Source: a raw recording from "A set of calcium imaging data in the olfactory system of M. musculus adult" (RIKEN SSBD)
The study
In vivo two-photon GCaMP imaging of sensory neurons, their axon terminals in olfactory bulb glomeruli, and mitral/tufted cells, comparing activity during nasal airflow (natural breathing, artificial sniffing or continuous flow) and during odors at several dilutions.

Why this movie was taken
It is one of many recordings, with a periodic-airflow counterpart (one artificial sniff per 0.6 s). Here airflow is continuous and the odor is benzaldehyde 1:1000; both are inferred from file labels, and the odor itself may be pulsed. The cells are inferred to be mitral/tufted cells (dendrites in glomeruli); the GCaMP variant is not recorded. Both panels show the same 509 x 24 µm strip (0.66 µm per pixel, enlarged 3x). Top: fluorescence in gray. Bottom: dF/F against the mean of 41-46 s, blurred by 4 µm: black no change, red +30%, yellow +80%, white +150% or more, blue -25%, cyan -50%. The 188 frames, 0.106 s apart, each average 3 scans and cover 41.0-60.8 s of a 315 s recording. Odor times are not recorded; the first of six onsets is inferred at about 48 s from other trials' signals. No motion or bleaching correction; detector offset not subtracted.

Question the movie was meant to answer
Does fluorescence change around the inferred odor time under continuous airflow, and if so where, when and with what time course?

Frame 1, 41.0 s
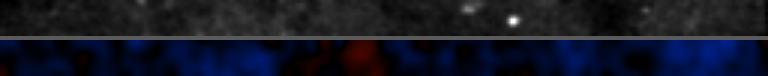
The strip probably crosses several glomeruli of the mouse olfactory bulb, where GCaMP is inferred to fill the apical dendritic tufts of mitral and tufted cells. Each glomerulus gathers the axons of sensory neurons expressing one odorant receptor. Their glutamate depolarises the tufts, and calcium entering through receptors and voltage-gated channels brightens GCaMP, while periglomerular and short-axon cells restrain both the axon terminals and the tufts. In other work, sensory neurons also respond to airflow pressure itself, and sniffing packages input into rhythmic bursts. Continuous flow removes that rhythm, so the experiment asks what benzaldehyde alone evokes, in which glomeruli, and whether activity persists, adapts or turns into suppression.

About 7 s before the inferred odor onset, the network appears to be at rest. Dim, fairly even fluorescence fits fine dendrites packed into neuropil, and the compact bright spot, about 7 µm across, could be a small cell body, a thick dendrite cut across or autofluorescent material; brightness alone does not show that it is active. Most of the tissue lies slightly below its 41–46 s mean, and one patch roughly 100 µm from the spot lies slightly above. These weak departures could be spontaneous calcium fluctuations, noise or slight tissue motion, so a single frame cannot establish activity.

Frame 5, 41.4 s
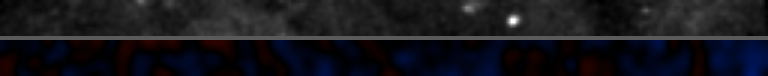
The mitral/tufted network stays near rest, with no sustained or coordinated calcium rise under continuous airflow. The weakly raised patch noted at 41.0 s fades over about 0.3 s. Another stretch of neuropil, roughly 150–220 µm from the bright spot, rises slightly at 41.3 s and largely falls back by 41.4 s.

Small, unsynchronised glutamate inputs to the tufts could cause such fluctuations. However, the second lasts only about 0.1 s, brief for many GCaMP signals, which usually decay over hundreds of milliseconds. Photon noise in dim tissue or slight movement is at least as likely, so neither counts as a response.

The compact bright spot holds steady, so its brightness reflects no visible change in calcium. A dim gap about 25 µm wide interrupts the neuropil beyond it and is probably a blood vessel or a border between glomeruli. This flicker sets the floor that an odor response must exceed.

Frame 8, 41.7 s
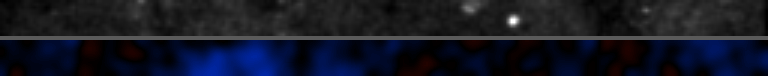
A stretch of tuft neuropil about 65–70 µm long, 150–220 µm from the bright spot, may be losing calcium: its GCaMP signal slides from near its mean at 41.4 s to about 10% below it on average, and roughly 15% in its core, by 41.7 s. The fall deepens over three successive frames and fills a compartment about the width of a mouse glomerulus, while most neighbours move by 5% or less. That makes random photon noise less likely, although the swing is small.

Tufts in one glomerulus share sensory input and are coupled electrically and by glutamate spillover, so they could quieten together. Calcium clearance after weak ongoing activity would suffice; periglomerular inhibition is possible but not shown, and a dip below the reference mean need not mean active suppression. The bright spot keeps its place to within about 0.1 µm, which argues against lateral movement, though a local focus change remains possible. Coming well before the inferred odor onset, this is probably spontaneous.

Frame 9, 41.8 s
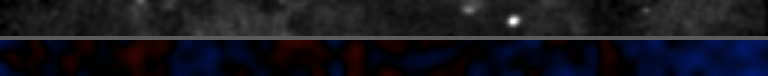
The tuft neuropil that dimmed by 41.7 s is mostly back near its mean 0.1 s later, with a weak deficit left only on the side farther from the bright spot, so the network still appears to be at rest. A dip of about 10% that reverses within one frame is too brief to count as inhibition or as a lasting loss of calcium. Renewed calcium entry in tufts that share one input could brighten GCaMP this quickly. The spot stays within about 0.1 µm of its place throughout, so lateral movement is not a good explanation, but a small focus change or noise in dim neuropil remains possible.

Beyond the dim gap, neuropil is now slightly lower, about 6% below its mean, while a few scattered patches elsewhere are slightly raised. Nothing here shows inhibition spreading between glomeruli; an odor response should outlast and exceed such swings of about 5–10%.

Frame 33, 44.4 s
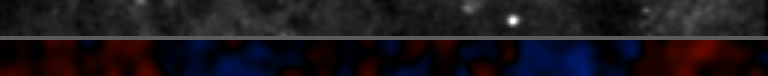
The mitral/tufted network still appears to be resting, with weak calcium signals that wax and wane without a sustained response. The swings are not equal everywhere. The tissue between the bright spot and the dim gap falls about 7–8% below its mean around 43.3 s, rises 8% above it at 43.9 s and is again about 7% low at 44.4 s. In the periodic-airflow counterpart the same stretch rises and falls with every artificial sniff, at 1.7 Hz and by roughly 10–20%, so it probably contains tufts of an airflow-sensitive glomerulus. In other work airflow alone drives sensory axons in about half of all glomeruli [PMC13116878]. Under continuous flow that rhythm is absent here, leaving slower, irregular drift that could reflect weak flow-driven or spontaneous input.

Tufts beyond the gap stand about 5% above their mean at 44.4 s (12% at most), no higher than at 42.6 s, so this is not a separate event. The tufts 150–220 µm from the spot also wander, by about 4% either way. All of this precedes the inferred odor.

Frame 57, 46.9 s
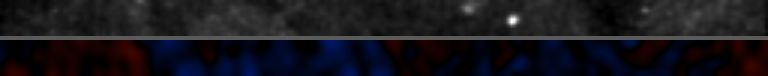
One glomerulus probably has a brief spontaneous burst before the inferred odor. The tuft neuropil 150–220 µm from the bright spot climbs over about 0.5 s from slightly below its mean to 13% above it at 45.2 s, about 20% in its core, as a patch about 70 µm wide, and is back at its mean by 45.6 s. Shared sensory input or coupled firing of the tufts could load calcium together, with clearance ending the signal. Neighbours rise by 5% or less at the peak, and the bright spot stays within 0.2 µm of its place, so movement is an unlikely main cause.

A second compartment follows separately: the airflow-sensitive stretch between the spot and the dim gap rises to about 13% above its mean at 45.9 s and falls again within 0.3 s, while the first is nearly quiet. The two bursts differ in time, as independent glomeruli would.

The first tufts dip about 7% below their mean at 46.4–46.5 s and recover by 46.8 s, too briefly to show inhibition. Neuropil beyond the gap sustains no rise. An odor response must outlast or exceed these bursts.

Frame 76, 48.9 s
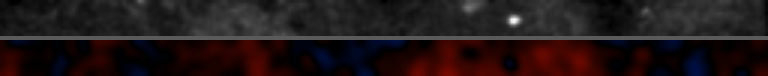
The mitral/tufted tufts on either side of the bright spot may be starting to respond to odor, though one frame cannot secure it. Tufts 20–70 µm to one side, among the steadiest until now, step from 2% below their mean to 7% above it at 48.9 s, higher than at any earlier time. The airflow-sensitive stretch between the spot and the dim gap rises to about 10% in the same frame, but it reached 13% at 45.9 s without odor. The rise spans about 120–140 µm, wide enough for two neighbouring glomeruli receiving sensory glutamate together, and comes about 0.9 s after the inferred onset.

The spot shifts by about 0.6 µm in this frame, so movement could contribute. Persistence would favour odor-driven calcium entry.

Before this, the tufts 150–220 µm from the spot and those beyond the gap rise together by 6–8% at 47.2 s and are both 4–8% low at 48.3 s. Weak shared input, from residual airflow changes for example, could link them, but a focus change is not excluded.

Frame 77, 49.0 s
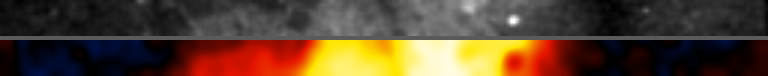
The mitral/tufted tufts now respond strongly, almost certainly to benzaldehyde, with calcium rising within about 0.1 s, roughly 1 s after the inferred onset. GCaMP climbs to about 120–140% above its mean 20–70 µm from the bright spot and to roughly 80–100% out to about 135 µm, where tufts were at or slightly below their mean one frame earlier. Tufts 155–220 µm away rise less, about 20–30%. This is many times the baseline swing, the spot holds its place, and the same compartments rise at almost the same time in the periodic-airflow counterpart.

Such an abrupt, joint rise suggests that odor reached many sensory neurons together, and their glutamate set off near-synchronous tuft depolarisation and firing. The stepped amplitudes probably reflect two or three glomeruli with different receptor input or slightly different start times. Tissue beyond the gap and the far end stays near or just below its mean, so the first wave is selective; inhibition there is not shown.

The 48.9 s rise in the tufts nearest the spot was probably the leading edge of this response; toward the gap it grew only to about 15%.

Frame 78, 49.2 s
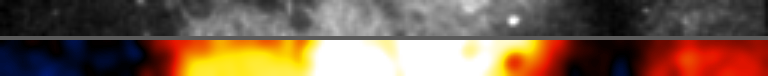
The odor response both strengthens and recruits another region: tufts beyond the dim gap, about 90–170 µm from the bright spot, go from roughly their mean to about 25% above it within 0.1 s, and to about 40% in their core. Their start lags the first responders by close to 0.2 s. Their receptors may need more benzaldehyde, crossing threshold later as odor builds up in the nose, but weaker drive or delayed relief from inhibition would also fit.

In the first responders, calcium entry still outpaces clearance. GCaMP now reaches or exceeds the 150% display limit out to about 135 µm on the other side of the spot, hiding differences between glomeruli there, while tufts 155–220 µm away more than triple to roughly 75–80%. The step between them persists, supporting separate glomeruli.

The gap and far end stay near or slightly below their mean, so recruitment remains selective. The bright spot rises by only about 45%, perhaps because steady fluorescence dilutes its fractional change, or because it merely receives light from the surrounding tufts.

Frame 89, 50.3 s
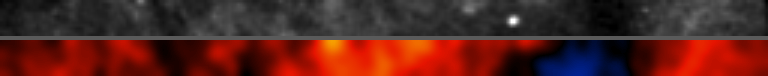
The benzaldehyde response comes in two surges instead of holding steady. Tufts beyond the dim gap pass the 150% display limit by 49.4 s, so weaker drive no longer explains their late start; slower recruitment or delayed release from inhibition remains possible. Calcium then falls in all responders, to about 40–70% in the first group at 49.7 s and to 25% beyond the gap at 49.8 s. The tufts nearest the bright spot rebound to the display limit at 49.8 s, their neighbours at 49.9 s, and tufts beyond the gap last, peaking near 115% at 50.0 s. By 50.3 s most responders sit at 10–40%.

The order repeats, with peaks about 0.65 s apart. Odor pulsing, residual breathing or feedback inhibition synchronising the tufts could pace them; the counterpart shows two surges about 0.5–0.6 s apart, so imposed sniffs are not required.

The airflow-sensitive stretch beside the gap behaves differently: it rises once, to about 55% at 49.5 s, skips the second surge and falls slightly below its mean by 50.3 s. The gap itself follows at half the size, probably by scattered light. The far end does the reverse of the responders, up 10% at 49.7 s, near its mean at 50.0 s and up 16% at 50.3 s, as release from inhibition or a late input might produce.

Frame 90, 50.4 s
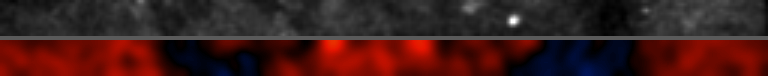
The tufts' benzaldehyde response is draining away, with calcium clearance now outpacing entry. Within 0.1 s GCaMP in the first responders falls from about 30–40% to 15–20% above its mean, and tufts beyond the gap ease to about 14%. The more weakly driven tufts, 155–225 µm from the bright spot, are already back at their mean, ahead of the stronger responders.

This trough is deeper than the one at 49.7 s, so drive is weakening between surges. Receptor adaptation, odor clearance or periglomerular inhibition could each contribute.

The far end stays about 16% above its mean while every responder falls. Before the odor it never strayed more than about 4%, and it brightens at nearly the same moment in the periodic-airflow counterpart, so this is a real, late odor-related rise. Responses at odor offset are known from neurons around bulb glomeruli [PMC3578271], and rebound from inhibition, slow sensory input or an offset response would all fit. Another surge near 50.6 s would support a rhythm.

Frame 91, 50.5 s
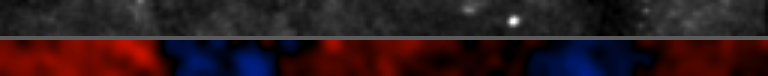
The first responders have nearly finished this round of benzaldehyde activity, with calcium clearance still ahead of entry. Their GCaMP falls to about 10% above its mean 80–135 µm from the bright spot and to about 5% nearer to it, while tufts beyond the dim gap ease to about 7%. No rebound has begun.

The weakly driven tufts, 155–225 µm from the spot, drop past their mean to about 6% below it, and the stretch between the spot and the gap is similarly low. Periglomerular inhibition outlasting sensory input could do this, but both deficits still match baseline swings.

The far end holds about 15% above its mean while its neighbours fall, for a third successive frame. That is far outside its baseline range and ends sharply at the border with the sinking tufts, so it is a separate, delayed activation. Slower sensory input, a response to the fall in odor or release from lateral inhibition could produce it.

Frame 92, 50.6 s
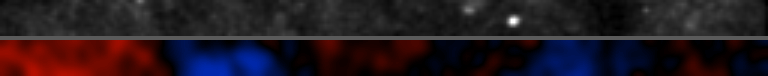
The burst of benzaldehyde activity has probably ended, because no third surge has begun by 50.6 s, about 0.65 s after the second peak. GCaMP in the first responders and beyond the dim gap settles to within about 5% of its mean. Sensory glutamate has probably fallen too low to drive the tufts together, through odor removal, receptor adaptation or presynaptic inhibition of the axon terminals.

The weakly driven tufts, 155–225 µm from the bright spot, keep sinking, to about 10% below their mean and roughly 17% in their core. This is the third successive fall below rest. It would suit lingering inhibition, but it only equals the brief dip at 41.7 s, so persistence must decide.

The adjoining far end still holds about 15% above its mean. Its sharp boundary with the sinking tufts fits separate glomeruli driven in opposite directions after the burst.

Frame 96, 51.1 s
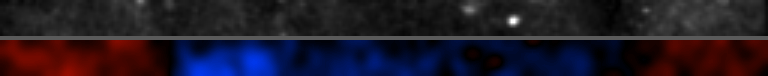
The benzaldehyde burst gives way to an undershoot that reaches several responders. The weakly driven tufts, 155–225 µm from the bright spot, sink from about 10% to 14% below their mean, more than 20% in their core, and have stayed below rest for about 0.6 s, longer and deeper than any baseline dip. The first responders 80–135 µm away fall to about 7% below their mean, also beyond their baseline range, and those nearest the spot to about 4%.

Periglomerular or short-axon cell inhibition could be reducing tonic activity, or presynaptic inhibition could be cutting sensory glutamate. In other work some glomerular neuropil shows odor-evoked decreases thought to arise postsynaptically [PMC3578271]. The spot keeps its place, and the same compartments undershoot by similar amounts in the periodic-airflow counterpart, which makes a chance focus drift unlikely.

The far end eases from 15% to about 10%, as a decaying late response would. Tufts beyond the gap lie slightly below their mean, then touch 7% above it at 51.1 s, within baseline swings.

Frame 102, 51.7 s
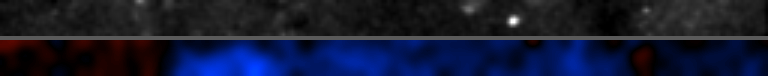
The weakly driven tufts, 155–225 µm from the bright spot, now hold a sustained undershoot. Their GCaMP stays about 15–16% below its mean, roughly 25% in its core, in every frame; because the detector offset is included, the true loss is larger. Their frame-to-frame fluctuation also drops to under a third of its pre-odor size, and their fine neuropil texture fades while fleck-like structures at their borders keep their brightness. Silenced tonic activity would cause all three; focus drift would not be expected to quieten the fluctuations. Lasting interneuron inhibition or less sensory glutamate could be responsible. Local blood-volume changes can also dim fluorescence [PMC12119086], so a vascular share is not excluded.

The first responders are suppressed too, reaching about 12% below their mean 80–135 µm away and 8% near the spot, two to three times their deepest baseline dip. The far end fades from 11% to about 2% while its neighbours stay low, completing a late response of about 1.5 s.

The airflow-sensitive stretch rises briefly to 3% at 51.4 s and returns to 10% low; tufts beyond the gap stay within 5% of their mean.

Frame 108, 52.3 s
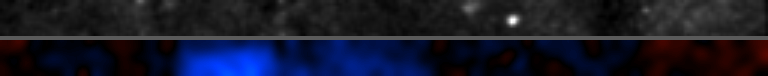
The weakly driven tufts, 155–225 µm from the bright spot, stay suppressed while the compartment nearest the spot drifts back toward rest. Their GCaMP holds 14–17% below its mean throughout, about 26% in the core, so the undershoot now approaches 2 s, and its borders do not move. Lasting inhibition or reduced sensory glutamate still fits best.

The first responders nearest the spot recover from 8% to about 2% below their mean by 52.3 s, whereas those 80–135 µm away remain 10% low. That difference supports two separate glomeruli and shows that suppression lasts for different times in each, perhaps because their local interneurons or tonic input differ.

Tufts beyond the gap step from about 3–5% below their mean to 5–6% above it at 52.1–52.2 s and ease again. This stays within baseline swings and no other glomerulus joins, so it is not a burst. The far end is now within about 4% of its mean, so its late response has ended.

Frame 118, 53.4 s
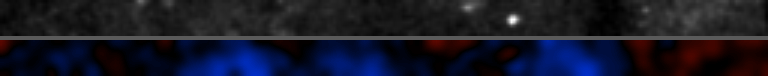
The weakly driven tufts, 155–225 µm from the bright spot, remain suppressed, and the first hint of recovery is uncertain. Their GCaMP reaches its lowest point, about 18–19% below its mean and 28% in the core, at 52.5–52.6 s, stays near 15% low to 53.1 s, then lies about 10% low at 53.2–53.4 s. Tonic calcium entry may be returning as inhibition wanes or sensory glutamate recovers, but three frames could equally be spontaneous fluctuation resuming around a still-depressed level.

The first responders 80–135 µm away hold 8–10% below their mean, steady and well below anything seen before the odor, while those nearest the spot are back at rest. The airflow-sensitive stretch between the spot and the gap sinks to about 12% low by 53.4 s, a little beyond its baseline range, during a spot shift of about 0.6 µm, so movement may contribute.

Tufts beyond the gap and the far end stay within about 5% of their means and show no new activity.

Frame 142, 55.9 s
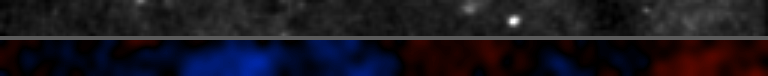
The weakly driven tufts, 155–225 µm from the bright spot, recover slowly from their undershoot, with brief fluctuations on top. Their GCaMP averages about 13% below its mean around 53.5–54.2 s and about 11% below it by 55.9 s, with single readings between 7% and 15% low. The deficit has now lasted over 5 s. A slow, patterned return would suit long-lasting inhibition, tonic input restored gradually, or depressed sensory transmission; a vascular contribution remains possible. The periodic-airflow counterpart shows nearly the same depth and pace in the same tufts, so chance focus drift is unlikely, and bleaching alone should not spare the neighbours.

The first responders 80–135 µm away follow a parallel course, easing from about 9% to 6% below their mean, while those nearer the spot lie 2–4% above theirs, a stable border that supports separate glomeruli.

The airflow-sensitive stretch recovers to near its mean, and tufts beyond the gap swing by about 5–7% either way, with no new odor burst.

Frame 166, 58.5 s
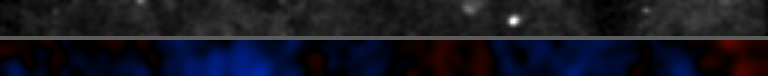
The weakly driven tufts, 155–225 µm from the bright spot, continue to climb out of their undershoot, and no glomerulus starts a new odor burst. Their GCaMP averages about 11% below its mean near 56.3 s and about 6–7% below it near 58.5 s, with single frames between 2% and 12% low. Tonic calcium entry is probably returning as inhibition wanes or sensory input recovers, and such small excursions are what resumed spontaneous activity would add.

The first responders 80–135 µm away recover in parallel, from about 6% to 4% below their mean. Two compartments returning together at this pace, more than 7 s after the burst, point to a shared slow process, for example lasting interneuron activity, recovery of sensory terminals or a local blood-volume change; the movie cannot separate these.

The airflow-sensitive stretch and the tufts beyond the gap both reach 7–8% above their means at 57.2 s and lie near or below them by 57.6 s. The two are only weakly linked over the whole recording, so this coincidence needs neither shared input nor tilt, and it lies within baseline swings.

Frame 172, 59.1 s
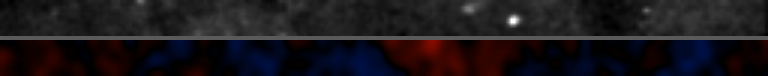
The weakly driven tufts, 155–225 µm from the bright spot, come close to leaving their undershoot. Their GCaMP lies about 9% below its mean at 58.6 s, then climbs almost frame by frame to only about 2% low at 59.1 s. This continues the gradual return under way since about 53 s, so tonic calcium entry is probably recovering as inhibition fades or sensory glutamate returns, although one reading near rest cannot show that recovery is complete.

The first responders nearest the spot, within about 75 µm, stand 5–7% above their mean from 58.9 s, with patches near 13%, while those 80–135 µm away are about 3% low. The border again suggests separate glomeruli, and weak spontaneous input to one is possible. The rise only slightly exceeds its baseline range and is about a twentieth of the benzaldehyde burst, so a new odor response is not shown.

Tissue on both sides of the gap rises 6–9% at 58.8 s and fades by 59.1 s, within baseline swings.

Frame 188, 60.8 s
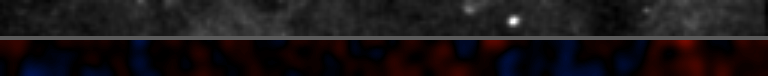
The weakly driven tufts, 155–225 µm from the bright spot, have nearly recovered and fluctuate again. Their GCaMP is near its mean at 59.2–59.4 s, 6% low at 59.6 s, near the mean at 60.0 s, 8% low at 60.3 s and near the mean at 60.8 s. The average deficit is now about 4%, and swings of this size resemble those the same tufts made before the odor, so spontaneous input is probably returning as suppression lifts. The spot moves by no more than about 0.3 µm, so lateral movement explains little. The suppression therefore began as the burst ended, was deepest at 51–53 s and faded over about 8 s.

Tufts beyond the gap and those nearest the spot lie about 2–7% above their means, with no new burst.

As the recording window closes, the network is near rest. Benzaldehyde evoked an abrupt, selective burst of two surges lasting about 1.5 s, which continuous airflow did not sustain, followed by slow suppression in some responders and a delayed rise at the far end. Whether odor removal, adaptation or inhibition ended the burst remains open.

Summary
In each olfactory glomerulus, sensory axons sharing one receptor release glutamate onto mitral/tufted dendrites (the inferred GCaMP-labelled cells), while local interneurons restrain both. From 41.0 to 48.8 s, under continuous airflow, the tufts showed only weak, mostly independent swings of about 5–13% per compartment, including brief probable spontaneous bursts at 45.2 and 45.9 s. At 49.0 s calcium rose abruptly, almost certainly in response to benzaldehyde. The tufts 20–135 µm from the bright spot passed the 150% display limit in parts by 49.2 s, and those 155–225 µm away reached about 100%. Tufts beyond the dim gap joined at 49.2 s and exceeded 150% by 49.4 s. Responders fell to about 25–70% at 49.7–49.8 s, then surged again at 49.8–50.0 s, past 150% in the first group and to about 115% beyond the gap. The burst was essentially over by 50.6 s. As it ended, the far end rose about 16% and faded by 51.7 s, while the weakly driven tufts fell 15–19% below their mean and the strong responders 80–135 µm from the spot about 10–12%. Both recovered over roughly 8 s, and by 60.8 s the network was near rest.

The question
Answered for this trial. Fluorescence clearly changes around the inferred odor time: the rise at 49.0–49.4 s is many times the baseline swing, involves probably four or more glomeruli, dips at 49.7–49.8 s, peaks again at 49.9–50.0 s and fades by 50.6 s. The stretch between the spot and the gap rises only once, to about 55% at 49.5 s, and the far end gives a small, delayed rise at about 50.2–51.5 s. A slow undershoot follows in three of the responding compartments, longest in the two farther from the spot. Onset, two surges, far-end rise and undershoot all recur in the periodic-airflow counterpart, which argues against chance movement or focus drift. Continuous airflow did not sustain activity, but the movie cannot show why. Odor timing is inferred, so the 1 s delay and whether odor was still present are uncertain. The 150% display limit hides peak differences, and the uncorrected detector offset makes all fractional changes too small. One airflow effect is visible by comparison: the stretch beside the gap follows each sniff at 1.7 Hz in the counterpart and loses that rhythm here.

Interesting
1. Tufts beyond the gap lagged the first responders by 0.1–0.2 s in both surges, and also in the counterpart. Lower receptor sensitivity or inhibition could delay them. The order is secure, the cause is not. Vary the concentration and repeat trials while imaging sensory terminals: a lag that shrinks at higher concentration and also appears in the terminals would favour receptor threshold.

2. Two surges about 0.65 s apart arose without imposed sniffs, and the counterpart also gave two, 0.5–0.6 s apart. Residual breathing, odor pulsing or circuit feedback could pace them. Confidence in a rhythm is low, because no third surge came. Record breathing and odor concentration alongside calcium; a rhythm locked to neither would favour circuit feedback, which GABA blockers should then alter.

3. After the burst, two responding compartments stayed below rest for about 8 s while the far end was briefly excited. During the deepest phase the weakly driven tufts also lost most of their spontaneous fluctuation and fine neuropil texture, as silenced tonic activity would predict. Confidence that this is odor-linked is high; inhibition, reduced sensory glutamate and a vascular contribution [PMC12119086] are not separated. Test with a calcium-insensitive red reference, glutamate imaging, no-odor trials and local GABA block.

